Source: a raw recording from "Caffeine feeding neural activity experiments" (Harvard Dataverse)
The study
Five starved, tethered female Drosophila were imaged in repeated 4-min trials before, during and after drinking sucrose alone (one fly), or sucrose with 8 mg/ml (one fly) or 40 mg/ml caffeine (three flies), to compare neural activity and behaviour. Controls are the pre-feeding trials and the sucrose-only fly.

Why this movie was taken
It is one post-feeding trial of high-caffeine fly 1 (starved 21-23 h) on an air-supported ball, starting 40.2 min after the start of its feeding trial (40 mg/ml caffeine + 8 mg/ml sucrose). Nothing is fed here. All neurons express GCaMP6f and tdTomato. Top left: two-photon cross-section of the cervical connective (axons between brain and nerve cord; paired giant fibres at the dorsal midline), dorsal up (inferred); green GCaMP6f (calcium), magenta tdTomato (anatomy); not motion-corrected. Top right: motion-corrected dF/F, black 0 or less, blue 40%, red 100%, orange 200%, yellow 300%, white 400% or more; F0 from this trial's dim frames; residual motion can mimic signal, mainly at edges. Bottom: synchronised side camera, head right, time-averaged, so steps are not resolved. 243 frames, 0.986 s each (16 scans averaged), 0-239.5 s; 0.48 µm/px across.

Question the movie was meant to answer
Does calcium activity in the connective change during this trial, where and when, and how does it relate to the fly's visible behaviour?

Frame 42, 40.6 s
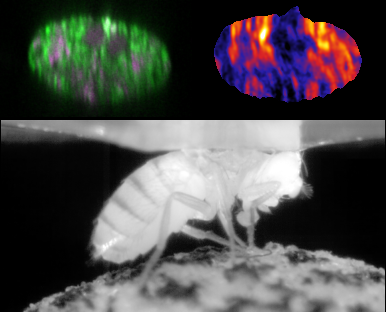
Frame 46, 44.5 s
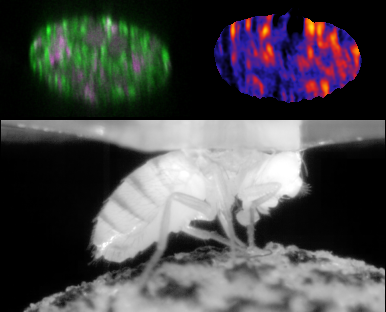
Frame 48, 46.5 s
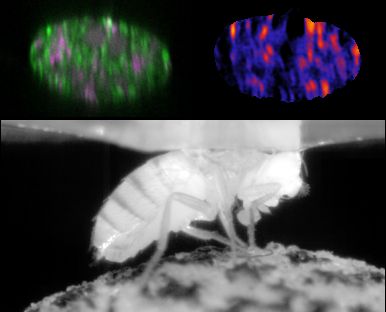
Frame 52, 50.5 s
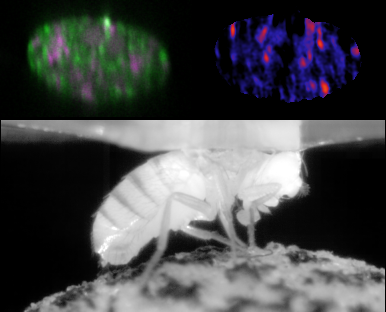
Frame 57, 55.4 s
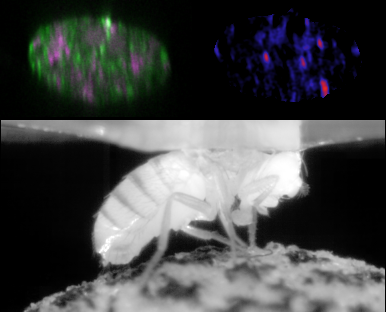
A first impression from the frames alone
Giant-fibre calcium seems to rise late and outlast the surge, reversing its contrast with the other axons. Frames: at 38.6-40.6 s the giant-fibre region is one of the darkest areas while neighbouring axons reach 300-400%. By 54.4-61.4 s a diffuse weak signal there (25-40% in the notes) stands above the mostly dark connective, with traces at 67.3 s. The notes favour spillover, but simple spillover should be greatest when the neighbours are brightest and should fall with them, which is the opposite of this order. Inference: a real, slow, subthreshold or few-spike calcium load in these wide axons, slow diffusion and clearance, or caffeine-sensitive store release. Wide axons are expected to clear calcium slowly because of their low surface-to-volume ratio. No escape movement is seen. The dim GCaMP6f baseline makes dF/F here fragile.

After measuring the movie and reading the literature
Giant fibres light up last, fade slowest
In one calcium wave in one caffeine-fed fly, the two widest axons in the neck nerve bundle brightened slightly after their neighbours and stayed bright about 10-15 s longer, an order the source paper already reports.

The tests that would name the cause, a giant-fibre-only sensor with spike recording or store block, cannot be run here, and one that could be run went partly against a simple account. What follows separates what is seen from what is inferred.

The giant fibres are two very wide descending axons of the fly's escape circuit. In this trial, 40 min after a high-caffeine meal began, a large calcium wave crosses the neck connective at about 36-50 s. In 2 of 2 giant fibres, in this 1 wave of 1 fly, the signal rises to half 3-4 s after the rest of the connective and falls to half at 54.2 s (right) and 61.1 s (left), against 45.4 s for the rest. Only the left has a later peak, 44.4 against 42.4 s. In the authors' motion-corrected dF/F the fibres are at 0.21 and 0.40 when the connective averages 0.77, then 0.26 and 0.28 when it is at 0.06, so the contrast does reverse.

This is not an artefact of display, averaging or blur. Raw GCaMP is still 24-27% up at frames 58-62 while core tdTomato moves 1-3%. Difference images show two disks shaped like the fibres. None of 53 non-overlapping disks elsewhere keeps as much of its peak, and tissue just above and below has faded. One-second averaging cannot make a tail of 10 s or more, but it limits any onset difference under about 1 s. An early upward drift of all signals, strongest in the fibres, is unexplained.

The cause is untested. A leaky integrator of the connective signal (tau 16.5 and 11 s) fits most of the wave and predicts a small later swell in this trial, so slow calcium removal may explain both lag and tail. Against it, residuals reach 6 sd, and the same constants overpredict the low-caffeine fly's activity by two to three times and fit worse than the instantaneous signal in this fly at 14 min and in fly 2 after feeding. Later firing, a separate drive or store release therefore remain open; wide bore is only inferred. One giant fibre of an unfed fly decays over 50-60 s, partly with tdTomato, a weak hint that caffeine is not required. No jump is seen. No other opened movie (0 of 4) has a wave.

The finding is already in print. The source paper, PMC9411199, states that in these waves the Giant Fiber neurons 'were last to become active and sustained high activity for longer periods of time' (Fig. 4h-j, Supplementary Fig. 13d-i), and leaves the origin open. Its figures could not be viewed. Only the decay times and controls for one wave are added here.

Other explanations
1. Optical spillover as main cause (about 0.05). Against: cores barely move at 37-40 s while rings are high, and stay high when rings have fallen; patches 14 px above and below have late fractions -0.84/-0.02 and 0.00/0.23 against 0.64/0.48 in the cores, so vertical blur does not supply it. For: the rims behave partly like the neighbours and the right GF's early fraction is not ordered by depth (0.13 centre, 0.09-0.12 further out).
2. Motion or focus change (about 0.03). Against: core tdTomato varies 1-3%; shifts within about 4 px at frames 25-84.
3. dF/F fragility (about 0.03). Against: raw increases of 24-37%.
4. Later or prolonged GF firing, or a drive different from the connective mean (about 0.35). For: sharp rise at 41-46, residual misfit, poor transfer of the integrator. Against: smooth decay, no jump.
5. Caffeine-triggered store release (about 0.2, may overlap). The paper leaves it open. For: the tail is not seen in the same fly at 14 min, but no wave occurs there. Untested.

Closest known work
PMC9411199 (opened): same dataset, same claim. Left as new: only decay times, a spillover/tdTomato check and an integrator fit, for one wave.
PMC4107854 (passages opened): surface-to-volume ratio and diameter shape calcium amplitude and decay in dendrite models; not axons, not fly.
PMC6197219 (opened, keyword only): earlier fly nerve-cord imaging; no match for giant fiber.
PMC6709211 (not opened, abstract): GF conduction and L-type calcium channels; no calcium imaging stated there.

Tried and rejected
Spillover as a scaled ring copy: rejected (patches above and below). Red-channel artefact: rejected. GF-only persistence: not quite, some small profiles persist. Integrator as a general GF rule: failed transfer in the low-caffeine, same-fly 14 min and fly 2 post-feeding movies. Long recruitment delay: not needed (best 1 frame left, 0 right). Exponential fit of the left tail alone is ill-determined (tau 35-84 s; right about 15 s). Apparent fast right-GF pulses in unfed fly 2 (frames 104-124): alternate with registration shifts and left tdTomato and are absent at the GF in the authors' motion-corrected map, so a registration artefact. Searches, titles and abstracts only: no direct measurement of GF calcium decay.

